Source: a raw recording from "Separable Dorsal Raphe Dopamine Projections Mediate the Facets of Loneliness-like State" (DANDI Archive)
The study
The authors ask how dorsal raphe dopamine input and 24 h of social isolation affect the way central amygdala neurons represent social and non-social stimuli. DAT-Cre mice express the red-light-gated channel ChrimsonR, or tdTomato as a control, in these dopamine neurons.

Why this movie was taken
It is one of many sessions, run group-housed with or without red light, or after isolation. Here a group-housed, freely moving male (C386, subordinate rank, ChrimsonR) is in a three-chamber arena, in a session with red light on dopamine axons in the amygdala. By protocol, 5 min of exploration precede 10 min with a juvenile mouse and an object under cups; the clip starts 6.7 min into a 16 min recording, in the second phase. Central amygdala neurons express GCaMP7f (brighter when active), imaged by one-photon miniature microscope through a GRIN lens. Left: spatially filtered fluorescence. Right: change from each pixel's 25th percentile in this clip. Any outer ring is the lens rim, which can flicker with motion; dark halos round active cells come from the filter. 200 frames, 0.3 s apart (6 raw frames averaged), 0 to 59.7 s; already motion-corrected. Scale, approach times and light-pulse times are not given; the clip was not chosen for its content.

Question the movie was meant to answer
Which central amygdala neurons change their activity during the social test in a light-stimulation session, when, and where in the field?

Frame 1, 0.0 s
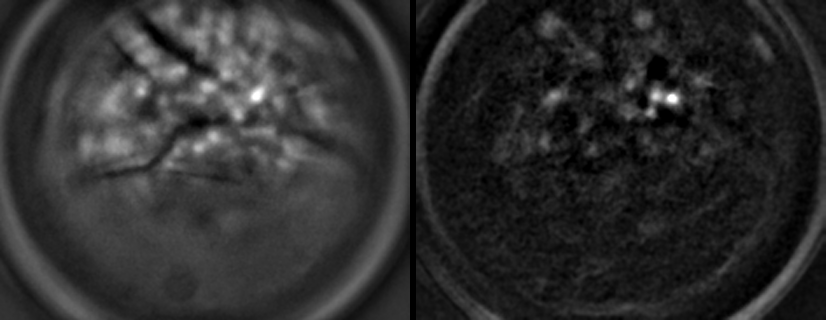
The central amygdala is built mostly of GABAergic neurons that inhibit one another and project out to drive defensive and appetitive behaviour. Dorsal raphe dopamine axons end among them; in other work these axons can also release glutamate, so red light on ChrimsonR could act through fast excitation as well as slower dopamine receptor signalling. The session asks which neurons change their firing while the mouse can visit a juvenile or an object. GCaMP7f reports this indirectly, through calcium that enters during spiking and clears over a fraction of a second to seconds.

The responsive neurons lie in one half of the lens field, packed around branching blood vessels whose haemoglobin absorbs light and leaves dark lines. Beyond the lowest vessels no cells are resolved, perhaps because tissue there is out of focus or poorly labelled.

At this moment activity is sparse. Two neighbouring neurons, and a weaker third beside them, are well above their baseline, while a few scattered cells are modestly raised and most are near rest. The dark patches around the active group may be filter halos, so they are not evidence of inhibition. Whether the mouse, the juvenile or light evoked this activity cannot be told.

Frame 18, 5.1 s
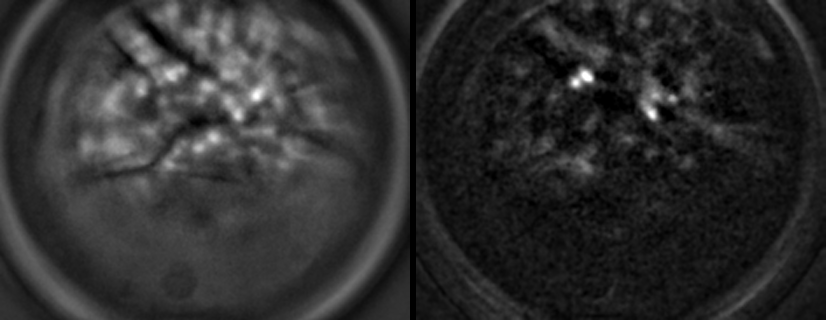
Central amygdala activity is redistributed rather than rising across the field: several neurons start up within about a second of each other while another falls. In the cluster active at the start, the brightest neuron drops steeply between 1.2 and 1.8 s, as expected when firing slows and GCaMP7f unloads its calcium, then partly recovers around 3–4 s. The third, weaker cell beside it brightens from 0.9 s and stays high to 5.1 s; it looks elongated and may be two touching cells. A signal held for over 3 s probably needs repeated spiking, since one brief burst should have faded.

A separate pair beside the thick upper vessel begins to rise at 1.5 s and builds steadily until it is strongly active at 4.2 and 5.1 s. The two cells climb together, suggesting shared input, although one-photon light spilling between neighbours could exaggerate that. Handover by mutual inhibition is possible, but the pair starts within about 0.6 s of the first cluster's persistent cell and both stay active, so common excitation or independent inputs fit better. The lens rim flickers around 0.9–1.8 s, so the faint, broad changes then may be motion.

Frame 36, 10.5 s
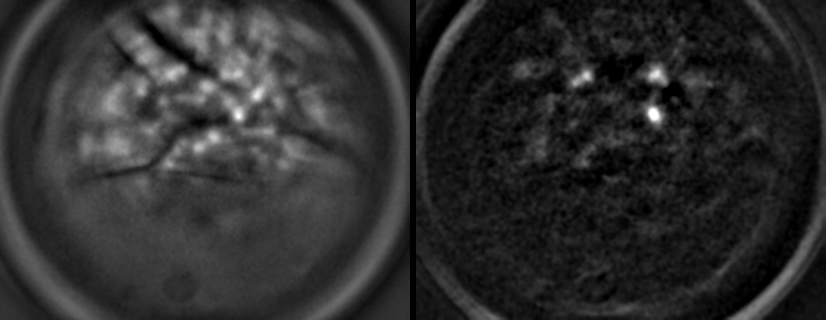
The active set of central amygdala neurons keeps turning over while one cell fires on. The pair beside the thick upper vessel stays high until about 8.7 s, then both cells dim by 9.6 and 10.5 s without reaching rest. A decline this gradual, after several seconds of signal, probably means firing is tapering rather than stopping abruptly. Their shared rise and fall supports common input, though mixed light remains possible.

The elongated source in the first cluster shortens: its upper end fades by 8.7 s while its lower end stays bright as a compact, round cell. This strengthens the earlier suggestion of two touching neurons, one now quieter. A small neighbour also returns to near rest by 7.8 s.

Just above the persistent cell, a new neuron or tight group brightens diffusely at 9.6 s and clearly by 10.5 s. Recruitment remains local, with no field-wide surge such as strong common excitation would produce; whether light or social contact contributes is unknown.

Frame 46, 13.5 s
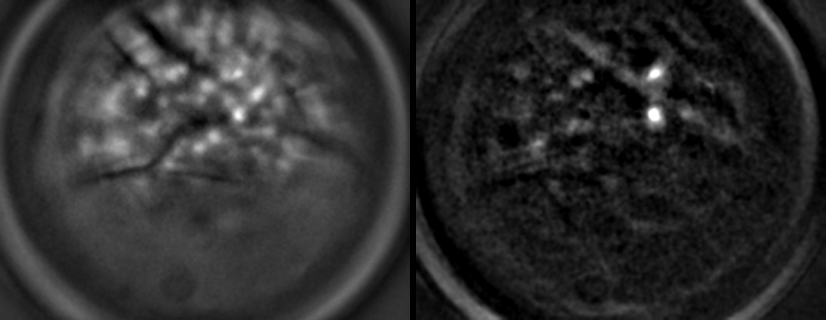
Two nearby central amygdala neurons now carry most of the activity. The newly recruited source just above the persistent cell strengthens from 10.5 to about 12 s and tightens into one compact spot, so it is probably dominated by a single neuron, and it is still high at 13.5 s. The persistent cell has stayed bright for over 11 s, far longer than GCaMP7f takes to clear, which points to sustained spiking. Because both cells stay active together, one is evidently not silencing the other; shared excitation or independent tonic firing fits better.

The pair beside the thick upper vessel keeps fading slowly and still holds about half its peak signal at 13.5 s. A decline this much slower than the indicator itself means firing is winding down rather than finished.

At 13.5 s, streaks along the vessels coincide with a shift of the lens rim, so they probably reflect tissue movement. A small source near the lower vessel rises at 12.9–13.5 s, but that same movement leaves its activity uncertain.

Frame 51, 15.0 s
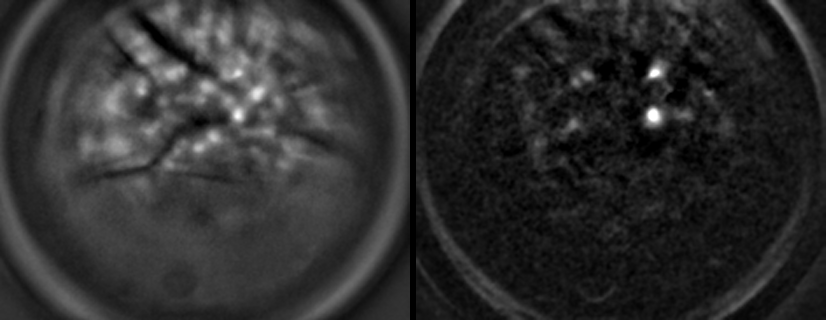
The same two central amygdala neurons keep dominating, and no new cell clearly joins them. The persistent cell holds its calcium signal almost unchanged to 15.0 s, which extends the case for sustained spiking. Its upper neighbour stays high to about 14.4 s, then looks somewhat smaller and dimmer by 15.0 s. That could be the start of slower firing, but the lens rim shifts at the same time, so the drop is not yet secure. The two cells lie roughly three cell widths apart, across the thick upper vessel, so spilled light is unlikely to explain their shared activity; if the drop is real, they are also separately controlled.

The pair beside the thick upper vessel stays at roughly half its peak with little further loss, perhaps reflecting residual firing.

The streaks beside the vessels mostly disappear by 14.1 s, supporting tissue movement as their cause. The small source near the lower vessel weakens over about the same second, so it was either a brief, small calcium event or part of that movement. The population still shows no shared surge.

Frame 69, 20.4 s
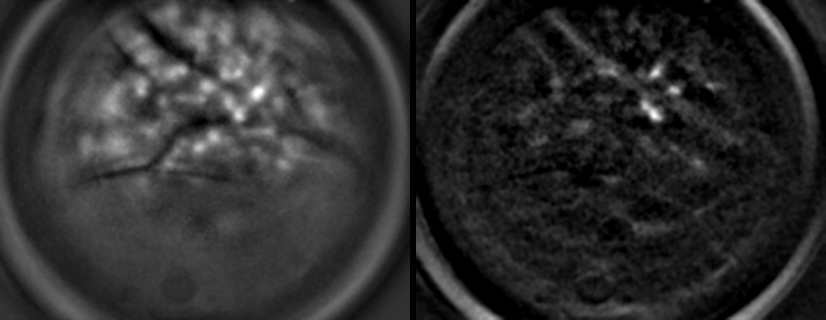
The two dominant central amygdala neurons are winding down together. The upper cell dims progressively from 15.0 s; the persistent cell is still strong at 16.8 s, then weakens clearly by 18.6–19.5 s. At 19.5 s the lens rim is quiet, so the loss is unlikely to be only movement. Both cells stay above baseline and decline over seconds, slower than GCaMP7f should clear after firing stops, so they are probably slowing, not silent. Because the upper cell's fading is followed so closely by its neighbour's, the earlier hint of separate control weakens, and waning shared drive becomes plausible.

Other cells come up as these decline. A third neuron, between and to one side of them, climbs steadily from about 17.7 s and is stronger by 20.4 s, where an already bright cell sits. A dark crescent beside it suggests some displacement, but the surrounding tissue moves far too little to produce most of the rise. A source against the edge of the thick upper vessel also rises around 18 s, probably inflated by the bright vessel streak at 18.6 s. From about 20 s the upper lobe of the persistent cell, the part that fell quiet by 8.7 s, brightens again over several frames, so a separate adjoining neuron is probably firing.

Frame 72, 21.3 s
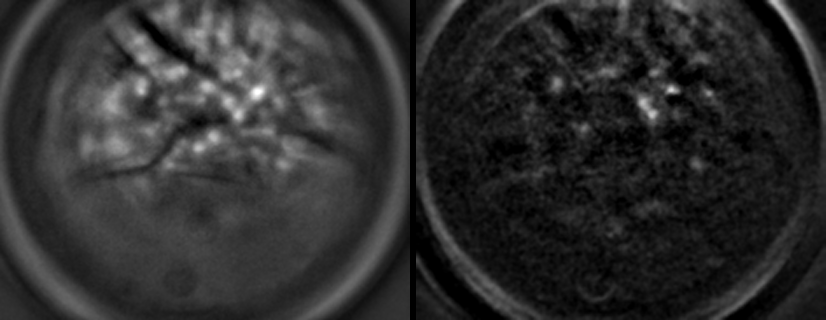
The central amygdala neurons are now sharing activity across several modestly active cells as the two dominant ones slow further. The upper cell shrinks to a weak spot by 21.3 s and the persistent cell dims too, though the rim moves again at 21.3 s, so the last step is less certain.

The third neuron beside them stays bright at 20.7 and 21.0 s, when the rim is nearly still, which makes real firing more likely than displacement. The persistent cell also stays elongated in those still frames, which strengthens the case that its upper lobe is an adjacent neuron firing again.

A cell beyond the earlier pair, on the side away from the thick vessel, and another isolated cell beyond the main cluster, toward the lower vessel, are also raised throughout, whereas the vessel streaks vanish. The isolated cell has only just come up, over the last second or two. These scattered signals suggest separate, weak drives, with no synchronous surge pointing to a light pulse.

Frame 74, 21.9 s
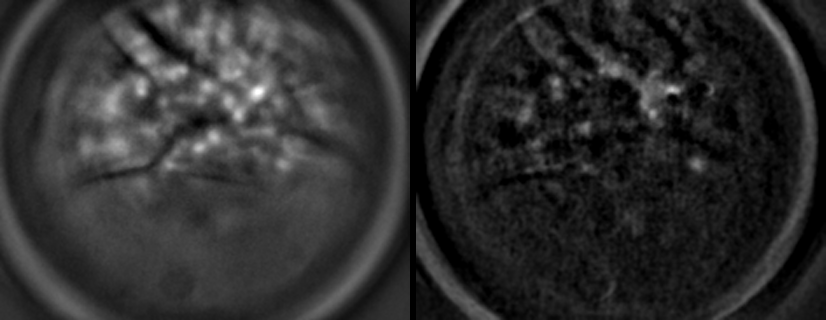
The persistent central amygdala neuron is probably still slowing. It dims from 21.3 to 21.9 s, and its upper lobe becomes buried in a diffuse glow reaching toward the thick upper vessel. That glow could be out-of-focus cells or neuropil becoming active, but it strengthens within 0.6 s while vessel edges streak and the rim shifts, so movement or a focus change contributes.

The third neuron stays bright at about the level it reached a second earlier. A dark patch beside it sharpens, the pattern left when a constantly bright cell is displaced, but the tissue around it shifts by only a small fraction of a cell width, too little to make most of its signal; real firing remains the better reading. A smaller neighbour turns from a spot into a thin crescent, and its signal, unlike the third neuron's, is weak enough for displacement to explain.

The isolated cell beyond the main cluster remains raised as a compact spot, slightly stronger at 21.9 s, consistent with ongoing firing. No synchronous recruitment is evident.

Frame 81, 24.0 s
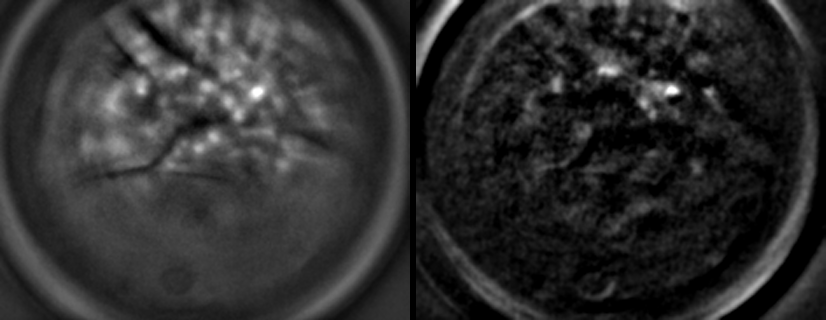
The persistent central amygdala neuron goes on quieting. With the lens rim nearly still at 22.2 s, the diffuse glow resolves into a few compact cells over a faint raised background, so its swings are largely movement, though some out-of-focus activity may remain. The persistent cell is then only modestly raised and weaker still by 24.0 s, consistent with firing winding down.

The isolated cell beyond the main cluster keeps most of its signal, dipping by about a quarter between 22.5 and 24.0 s, so its firing probably continues at a low rate.

The source against the thick upper vessel's edge strengthens at 23.4–24.0 s. It is a different cell or cell group from the pair active at 4–9 s: it lies more than a cell width away, nearer the vessel, and the original pair goes on fading. The third neuron brightens over the same second. Because both rise as the rim shifts strongly, and faint curved edges appear in the half without resolved cells, displacement probably adds to real activity in both. The third neuron's smaller neighbour turns from crescent to spot with a streak, which fits displacement. No synchronous recruitment suggests a light-driven response.

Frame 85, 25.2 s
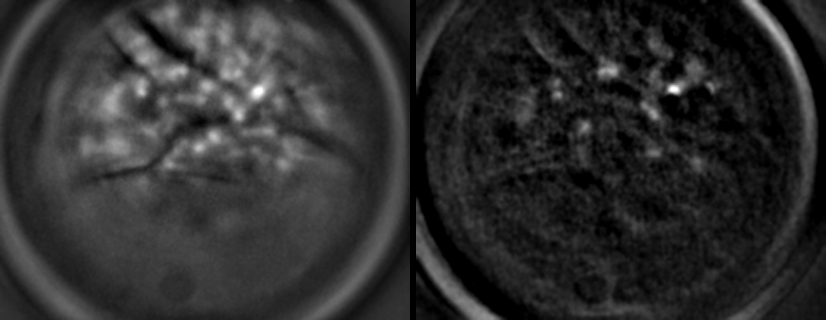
The third central amygdala neuron and the source at the thick upper vessel's edge carry most of the activity, and no new cell clearly joins. The vessel-edge source is bright at 24.0–24.3 s, then somewhat weaker but still strongly raised at 25.2 s. Because a compact signal survives when the lens rim shifts a different way, real firing is likely, with movement probably exaggerating its earlier brightness. The third neuron likewise stays high through the same swing, so its signal is mostly calcium even though the dark patch beside it widens.

Around the formerly persistent neuron, a diffuse patch lasts to about 24.9 s, then shrinks within 0.3 s to a small elongated source as the rim jumps. That is abrupt for several cells to unload GCaMP7f calcium together, so most of the patch was probably displaced or defocused light; the compact source it leaves is brighter than before the jump and may be renewed low firing.

The third neuron's smaller neighbour becomes a crescent again and remains unresolved. The isolated cell toward the lower vessel and another above the third neuron hold modest signals, consistent with weak ongoing firing. Nothing suggests a shared response to light or social contact.

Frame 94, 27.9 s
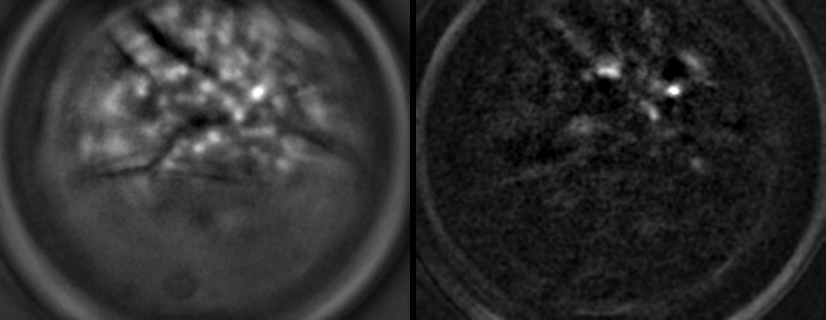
The central amygdala neurons hold a sparse, local pattern of activity, with no clear new recruitment. The source at the thick upper vessel's edge stays raised throughout, including at 26.1 s when the lens rim is nearly still, so its firing is now better supported. Its further brightening by 27.6–27.9 s comes with a new dark patch beneath it, so that part may be movement. The pair active earlier, farther from the vessel, shows only a small, brief rise around 27 s in one of its cells.

The third neuron also stays bright at 26.1 s, while the dark patch beside it nearly closes. This favours a real calcium elevation, probably from sustained firing, with displacement adding to it in other frames. By 27.9 s a cell-sized dark patch lies above it, meaning that spot is below its own usual level; a filter halo or a neuron that happens to be quiet would both look like this. Its small neighbour shrinks to a faint ring, then nearly disappears, as displaced light would.

The formerly persistent neuron remains a small elongated source, steady at a modest level, and the isolated cell toward the lower vessel stays raised, consistent with low ongoing firing. These separate, steady signals show no shared response that would suggest a light pulse.

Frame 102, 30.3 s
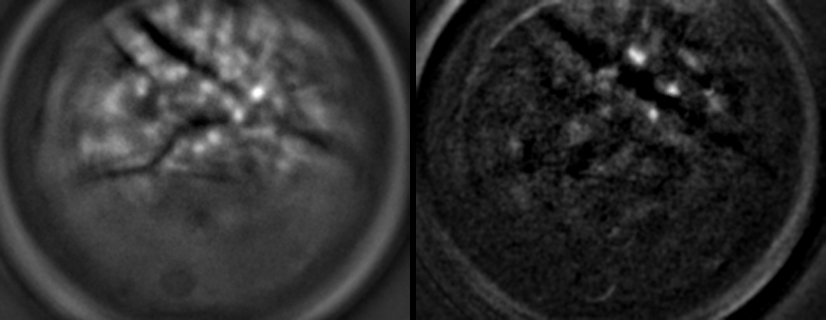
New central amygdala sources come up within about a second, as the thick upper vessel darkens. On the vessel's far side, a compact source climbs from 29.4 s and is bright at 30.0–30.3 s, as a neuron loading GCaMP7f through repeated spiking would. At 30.0–30.3 s, weaker sources also begin near the outer end of the lower vessel and beside it, well away from the darkened vessel, so displacement there is an unlikely cause. Nearly coincident starts in separate places allow some shared drive.

From 29.4 to 30.0 s a dark band opens along the upper vessel. It is dark across the vessel's width rather than dark on one side and bright on the other, and the lens rim shifts little, so sideways displacement is a poor explanation; a focus change or more blood in the vessel would fit, and this movie cannot separate them. The source at the vessel's edge, steadily raised to 29.4 s, loses about half its signal as the band opens, so its loss may be shading rather than quieting.

The formerly persistent neuron becomes compact and brightens modestly by 29.1–30.0 s, perhaps with renewed firing. The isolated cell toward the lower vessel fades by about 29.1 s, so its low firing has probably lapsed. The third neuron stays bright, dimming at the end.

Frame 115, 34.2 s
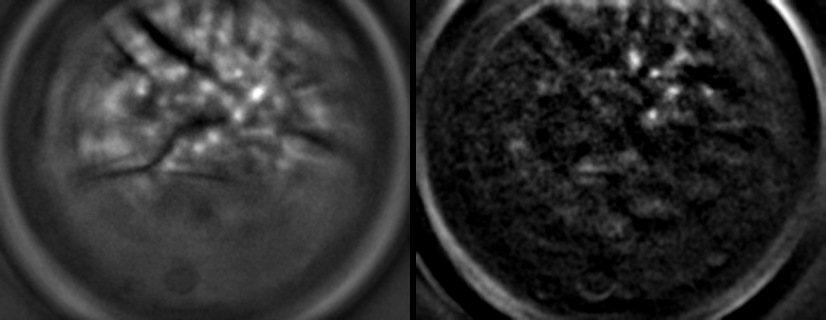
The central amygdala neurons recruited around 30 s keep firing, and an earlier participant returns. The source across the thick upper vessel stays bright at 31.5 s, after most of the dark band has closed, dims by 32.4 s and recovers by 33.9–34.2 s, which confirms its recruitment. The outer lower-vessel spot and the source beside the lower vessel, up since about 30 s, hold modest plateaus. That makes several separate places active within about 1.5 s, but still only a minority of sources, not a field-wide surge.

The neuron between the across-vessel cell and the third neuron then rises: barely visible at 32.4 s, clear by 33.0 s and compact and bright at 33.6 s, as expected if spiking loads GCaMP7f over about a second. It sits where the persistent cell's upper partner fired at 10–20 s, so this is probably that neuron's second bout rather than a new recruit. Its rise begins before the lens rim shifts strongly. An elongated source above the third neuron comes up at about the same time.

The formerly persistent neuron stays active as a compact cell. The third neuron is bright until 33.3 s, then smaller at 34.2 s, during rim movement.

The vessel band turns into a bright streak at 32.4 s and darkens again at 33.6 s. Such quick reversal, with little sideways offset, fits focus or blood-volume changes better than lateral displacement.

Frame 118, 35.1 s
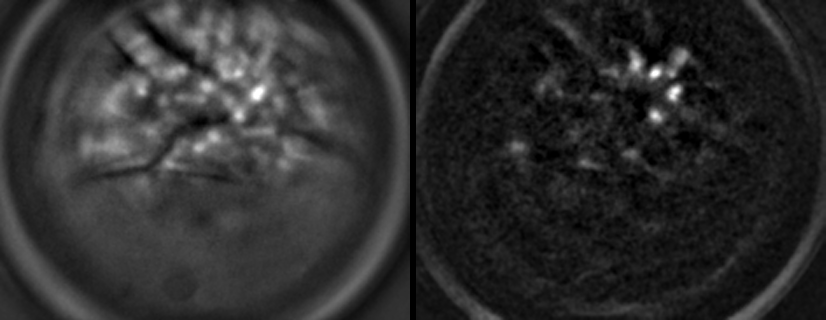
A small group of central amygdala neurons is active together, and it stands out more clearly as the tissue settles. By 35.1 s, when the lens rim is much quieter, the cell across the thick upper vessel, the persistent cell's upper partner, the third neuron and the persistent neuron are all compact and bright, with a weaker elongated source above the third neuron. The persistent neuron and its upper partner were also the dominant pair at 10–17 s, so they now share a second bout, as a recurring ensemble with common input might. The last three named cells sharpen together within 0.3 s as the rim settles, so that step is probably restored alignment rather than a synchronized burst. The third neuron's shrinkage at 34.2 s was therefore probably displacement, not slower firing.

Far from this group, the spot near the outer end of the lower vessel, up since about 30 s, condenses from a faint diffuse shape into a cell-sized one at 35.1 s. Its signal barely changes, so it probably reflects steady, modest firing seen more sharply. Broad patches in the half without resolved cells fade, as movement would predict. Activity remains local, with no sign of a field-wide light response.

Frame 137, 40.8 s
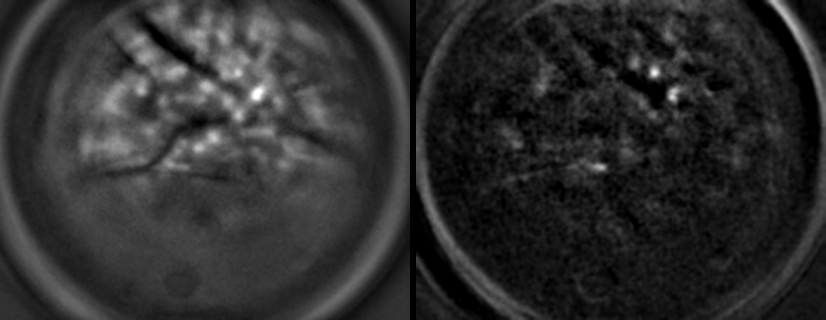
The active group of central amygdala neurons is breaking up, with cells quieting at different times. The persistent neuron stays bright to 37.8 s, then falls to about half by 39.0 s and is weaker still at 40.8 s. The lens rim has a similar offset at 36.9 and 39.0 s, so slower firing and calcium clearance are more likely than displacement. The cell across the thick upper vessel weakens from about 36.3 s as the dark vessel band reopens, so its timing is uncertain; at 40.8 s it is weaker than at 36.0 s under similar rim displacement, suggesting real quieting.

The persistent neuron's upper partner and the third neuron stay strongly active to about 40.2 s, probably through continued spiking, so the partners of the joint bout do not stop together. Both look smaller at 36.0 and 40.8 s, when the rim shifts the same way, so those dips are not secure.

Beside the lower vessel, a small elongated source jumps up at 37.2 s, peaks at 38.1–38.4 s and decays gradually through 40.8 s. Its two ends peak about a second apart, so two adjoining neurons are probably firing there. The fast rise and slower, seconds-long fall fit a burst followed by tapering spikes. This local turnover shows no shared light response.

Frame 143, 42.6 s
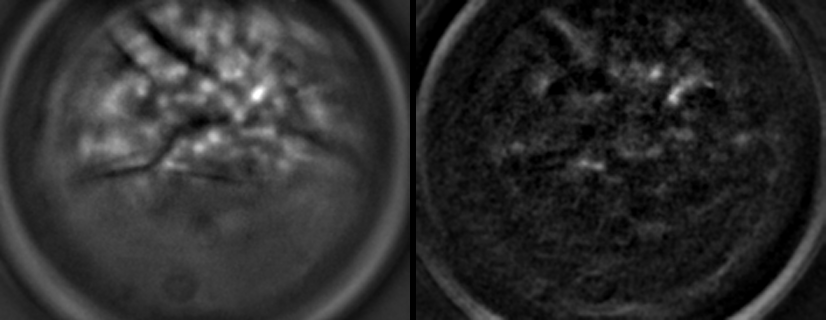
The central amygdala group that fired together is winding down, leaving weaker, scattered activity with no cell clearly joining. The third neuron and the persistent cell's upper partner both lose much of their signal between about 40.5 and 41.4 s. Tissue movement sharpens that step, but at 42.6 s, with the lens rim displaced as it was when they were bright, both are still well below their earlier level and the persistent neuron is nearly at rest. The loss is therefore mostly real, and its near coincidence fits waning shared drive or a common suppression. The third neuron's curved shape at 42.6 s may be displaced light or two adjoining sources.

The source beside the lower vessel stays raised from 41.1 to 42.6 s while the rim swings both ways, so real firing there, perhaps by two adjoining cells, is well supported; it is decaying slowly from its earlier peak.

On the other side of the thick upper vessel, a diffuse source is clearer at 41.1–41.4 s and still present at 42.3 s, consistent with modest firing. No shared surge suggests a light response.

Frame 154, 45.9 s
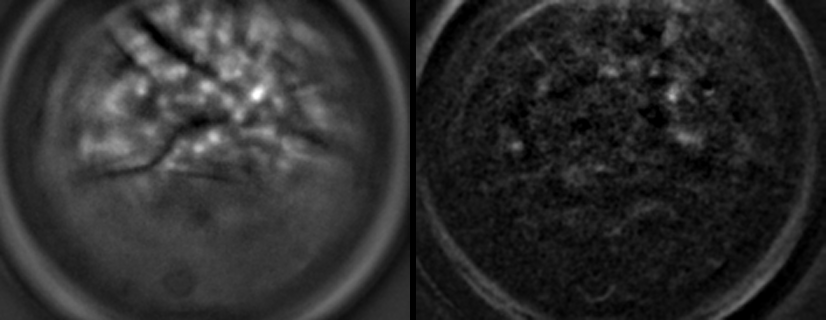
One spot in the central amygdala raises its firing while most others taper. On the lower-vessel side of the third neuron, a weak source climbs gradually to a maximum near 45.3 s and stays compact at 45.9 s despite changing tissue offset. Such a slow build suggests spiking that increases over seconds in one or two cells. Near the outer end of the lower vessel, the spot first seen around 30 s strengthens by about 44.1 s and stays at that level to 45.9 s, so it is probably firing persistently at a modest rate rather than in a brief bout; nearby vessel movement changes its apparent size.

The source beside the lower vessel fades gradually, weak by 45.9 s, as expected if its firing winds down. The persistent neuron is at rest, and its upper partner keeps weakening.

The third neuron changes from streak to diffuse patch to compact spot within seconds, so its shape is unreliable, but its average signal holds at about half its earlier level, which suggests reduced rather than absent firing. Staggered, local changes still give no sign of a common light response.

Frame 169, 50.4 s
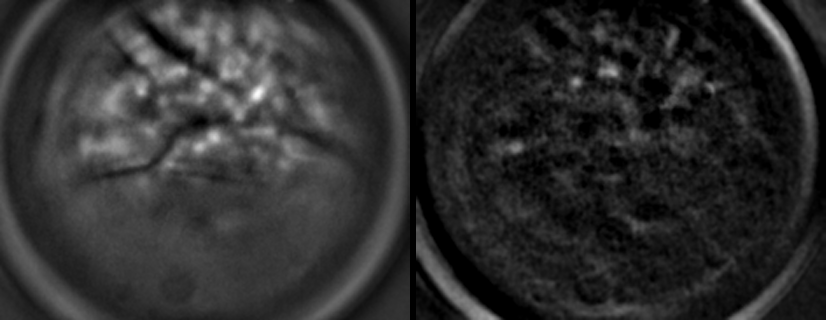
The active set of central amygdala neurons has turned over again, with several separate cells probably raising their firing over about 4 s. Two compact cells along the thick upper vessel brighten and remain up at 50.4 s. One is the source at the vessel's edge, active earlier around 18–33 s, which rises from about 45.9 s and further by 48 s. The other is the member of the 4–9 s pair farther from the vessel, which rises from 46.5 s to a peak near 48.9 s; its former partner stays at rest, so the two cells of that pair are not locked together. Persistence both with the dark vessel band open and after it closes argues for real calcium elevation. Across that vessel, near the lens edge, another source builds to 49.8 s; it thins to a streak at 50.4 s as tissue shifts, so its drop is uncertain.

The spot near the lower vessel's outer end strengthens at 47.4 s and stays raised, adding to its sustained firing. Meanwhile, the source on the lower-vessel side of the third neuron fades over seconds, consistent with slowing spikes. The third neuron's small neighbour changes shape repeatedly and remains unresolved.

Overlapping rises could reflect partly shared input, but there is still no field-wide surge pointing to light.

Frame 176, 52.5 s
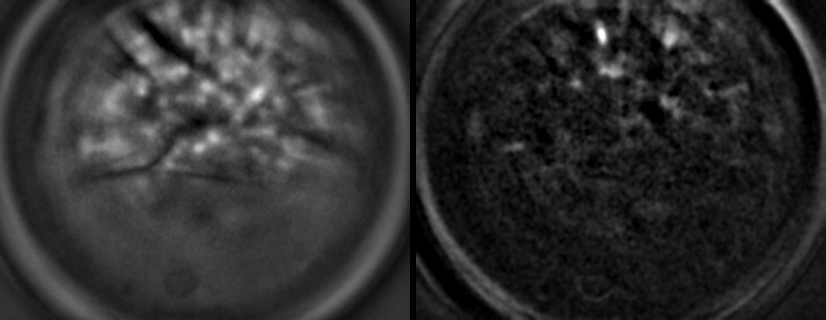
A new central amygdala neuron probably starts firing across the thick upper vessel, near the lens edge. It begins to rise just before 50.4 s, is distinct at 50.7 s, and brightens over about 2 s into a compact, slightly elongated source, the strongest in the field by 52.5 s. That build-up fits repeated spikes adding calcium faster than the cell clears it. Because it persists while the vessel turns into a bright streak (51.6–52.2 s) and after the streak vanishes, displacement alone is an unlikely cause.

The neighbouring source on that side, thinned at 50.4 s, is compact again by 51.0 s and stays raised. Its brightness follows tissue movement closely, so its earlier drop was probably movement. Two nearby cells active together may share input, though their onsets differ.

The two cells on the opposite side diverge: the one farther from the vessel holds a reduced, steady signal after its peak, while the vessel-edge source stays bright, its signal probably inflated by the streak until 52.2 s. The spot at the lower vessel's outer end weakens, consistent with its firing tapering. Compact dark patches now mark the sites of the persistent neuron and its upper partner, which are below their usual level in this clip: both have gone quiet. Recruitment is still local, not field-wide.

